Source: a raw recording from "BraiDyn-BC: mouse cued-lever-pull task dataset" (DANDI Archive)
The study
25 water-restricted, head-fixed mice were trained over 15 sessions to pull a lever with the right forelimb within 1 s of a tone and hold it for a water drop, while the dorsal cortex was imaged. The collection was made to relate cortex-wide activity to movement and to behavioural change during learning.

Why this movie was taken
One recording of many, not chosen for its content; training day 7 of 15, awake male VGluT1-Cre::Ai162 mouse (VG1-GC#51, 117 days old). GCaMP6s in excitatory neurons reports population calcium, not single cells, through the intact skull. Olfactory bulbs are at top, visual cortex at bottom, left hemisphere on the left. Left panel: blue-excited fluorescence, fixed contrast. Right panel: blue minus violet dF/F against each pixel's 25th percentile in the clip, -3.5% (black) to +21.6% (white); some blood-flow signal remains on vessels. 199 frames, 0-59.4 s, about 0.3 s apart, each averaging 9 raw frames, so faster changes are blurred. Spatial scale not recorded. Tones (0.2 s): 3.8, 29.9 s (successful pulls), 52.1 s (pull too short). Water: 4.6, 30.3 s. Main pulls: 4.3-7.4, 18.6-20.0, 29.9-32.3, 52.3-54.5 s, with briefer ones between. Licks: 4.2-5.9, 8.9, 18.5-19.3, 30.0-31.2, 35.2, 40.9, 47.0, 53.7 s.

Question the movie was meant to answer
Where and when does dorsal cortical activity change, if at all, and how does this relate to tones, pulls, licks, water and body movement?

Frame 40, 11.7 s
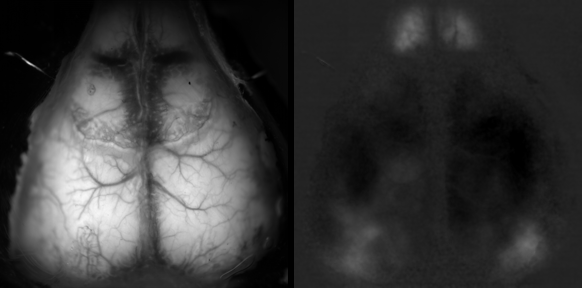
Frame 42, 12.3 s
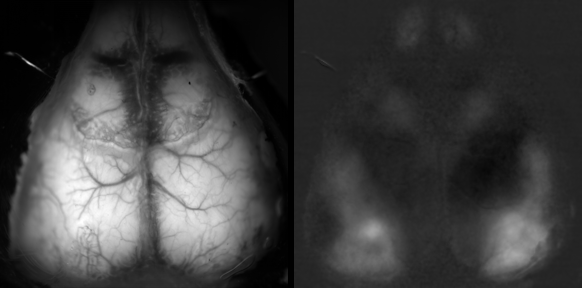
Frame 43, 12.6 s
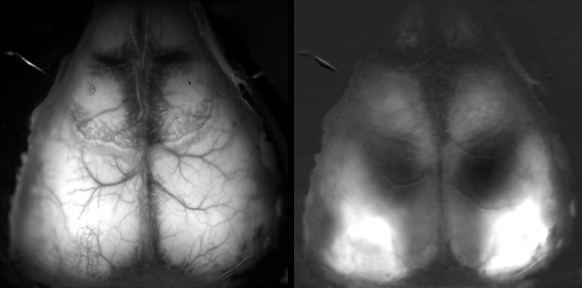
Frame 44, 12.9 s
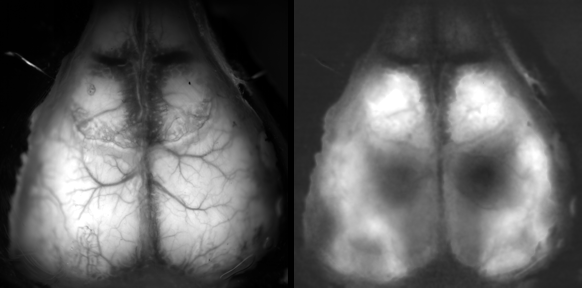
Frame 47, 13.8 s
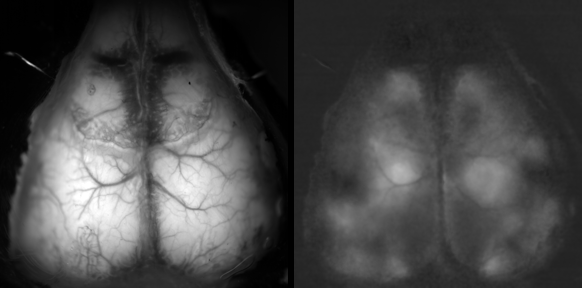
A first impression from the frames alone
Very strong back-to-front cortical event ending in a brief pull. Visual cortex exceeds the display ceiling at 12.6 s, frontal motor cortex exceeds it at 12.9 s, and the central patches rise only by 13.8 s. This is the strongest event among the frames shown and reverses the usual order, in which frontal and lateral areas lead. Visual signal falls quickly for GCaMP6s. It may be an arousal-related travelling wave, successive separate drives, or an aberrant synchronous discharge. Epileptiform events have been reported in some mouse lines with widespread GCaMP expression, so that alternative should be tested. A brief uncued pull starts at 13.2 s, so the event precedes movement, but this does not show that it caused it.

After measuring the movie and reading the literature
Brief back-to-front burst of activity across cortex
In one awake mouse, both visual cortices flared together and the frontal motor areas flared about 0.3 s later, shortly before an uncued lever pull; a similar visual-then-frontal burst was found once in one of five other clips, in another mouse with no pull soon after, so it looks like a large example of ordinary spontaneous activity, although an abnormal discharge cannot be excluded without electrical recording.

What cannot be decided comes first. Field potentials, pupil and face video, and unaveraged frames were not available, so neither the cause of this event nor an epileptiform origin can be tested here. A link to the pull was tested and not found: across six clips 6 of 35 sharp visual peaks precede a pull start within 1 s, against 4.6 by chance, p=0.30.

The event itself is real. At 12.6 s both visual cortices rose to about 22%; at 12.9 s frontal cortex reached about 20% and lateral bands 15-17%; central somatosensory patches peaked near 13.8 s. The frontal trace matches the visual trace shifted by one frame (r=0.96) far better than unshifted (0.42). Averaging nine raw frames acts equally on all regions and cannot create this order, though it limits the lag to about 0.3 s. The signal is in the blue channel, the implied violet change is about 1% or less, and the brain did not move.

Sharp visual bursts are common: 34 in 4 of 5 other one-minute clips, some larger, with similar widths. The fast fall is therefore no mark of abnormality. The visual-then-frontal step is rare: 1 of 61 visual-step matches in the other clips, in another mouse, with no pull for 4.4 s, and 0 of 2 other clips of this mouse. In that look-alike the central patches rose together with frontal cortex, so 'central last' was seen once only. Burst order varies; the same mouse at rest on day 1 shows mostly zero-lag bursts.

My reading, about 60%, is a large spontaneous burst in which visual activity led frontal activity. Several measurements go against it. Within this clip the event is an outlier: visual prominence 22.7 with the next sharp peak at 6.5. The central rise began 0.30 s before the pull, earlier than at all eight other pulls measured, so it may not be the ordinary pull response. The claimed reversal of order holds for lateral cortex at six of eight pulls and for frontal cortex at three of eight.

The rival that matters is an epileptiform discharge, about 15%. The day-1 resting clip has 13 sharp global peaks in 59 s, within the published rate. Against it, published events are typically absent in visual cortex, pooled prominences show no gap, and the authors report no aberrant activity in a supplementary figure I could not see.

The nearest opened paper is PMC5604087; posterior-leading infraslow activity is known under anaesthesia (PMC9005199). What is left as new is two awake single bursts in two of four mice, which is a lead rather than a finding.

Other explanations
1. Epileptiform/interictal-like discharge: about 15%. Deciding test (LFP, unaveraged widths) cannot be run here. For: >10% dF/F, brief, bilateral; outlier within this clip; same mouse at rest day 1 has 13 sharp global peaks in 59 s, 0.22 Hz, inside the published >0.1 Hz; related Slc17a7;Camk2a-tTA;Ai93 mice 1/5 positive. Against: published events are mainly anterolateral and typically absent in visual cortex; 0.6-0.9 s visual ramp; one event in 59 s here; no gap in pooled prominences (though pooling mice can hide one); authors report none.
2. True posterior-to-anterior travelling wave linked to arousal: about 10%. Needs unaveraged onset maps and pupil, not available. For: ordered half-rises. Against: medial retrosplenial (about 6%) and central areas between the ends are weak at 12.6-12.9 s; order seldom repeats.
3. Eye movement, blink, light or whisk trigger: about 11%; untested, videos unavailable. For: visual-first. Against: no recorded cue.
4. Causal preparation of the pull: about 3%. Against: 6 of 35 vs 4.6 expected, p=0.30; look-alike without pull.
5. Motion, haemodynamics, display or averaging: <1% for the event itself.

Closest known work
Nearest opened: PMC5604087 (Steinmetz 2017): brief, bilateral, >10% dF/F events at >0.1 Hz in some GCaMP6 lines. Same: size, brevity, symmetry. Differs: anterolateral, typically absent in visual cortex; Ai162 not in the tables read.
PMC9005199 (review, opened): infraslow calcium activity with posterior leading anterior by ~0.5 s under anaesthesia; delta anterior to posterior. Same direction and order of delay; differs in anaesthesia and averaging over time.
PMC5550430 (opened): drug-induced V1 interictal events, focal; no frontal step in the passages read.
PMC13738511 (abstract only): resting cortex-wide rotation phase predicts cue-evoked pulls; no spatial detail.
PMC9671502 not opened (abstract: activity before self-initiated pulls). PMC6086366 (Ai162 source) not in the collection.
Left as new: only an awake single-burst visual-then-frontal sequence, seen twice.

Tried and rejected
Two-step template match ('both' list): flags many plain visual transients because the second step contains the visual decay; replaced by requiring a next-frame frontal rise >=10%. Half-rise order for zero-lag bursts: unreliable at 0.3 s bins, some values latch onto earlier peaks. Rapid fall as a mark of abnormality: common here. Pull link: tested, not above chance. ROIs in other movies placed by whole-image shift only, so area names there are approximate.

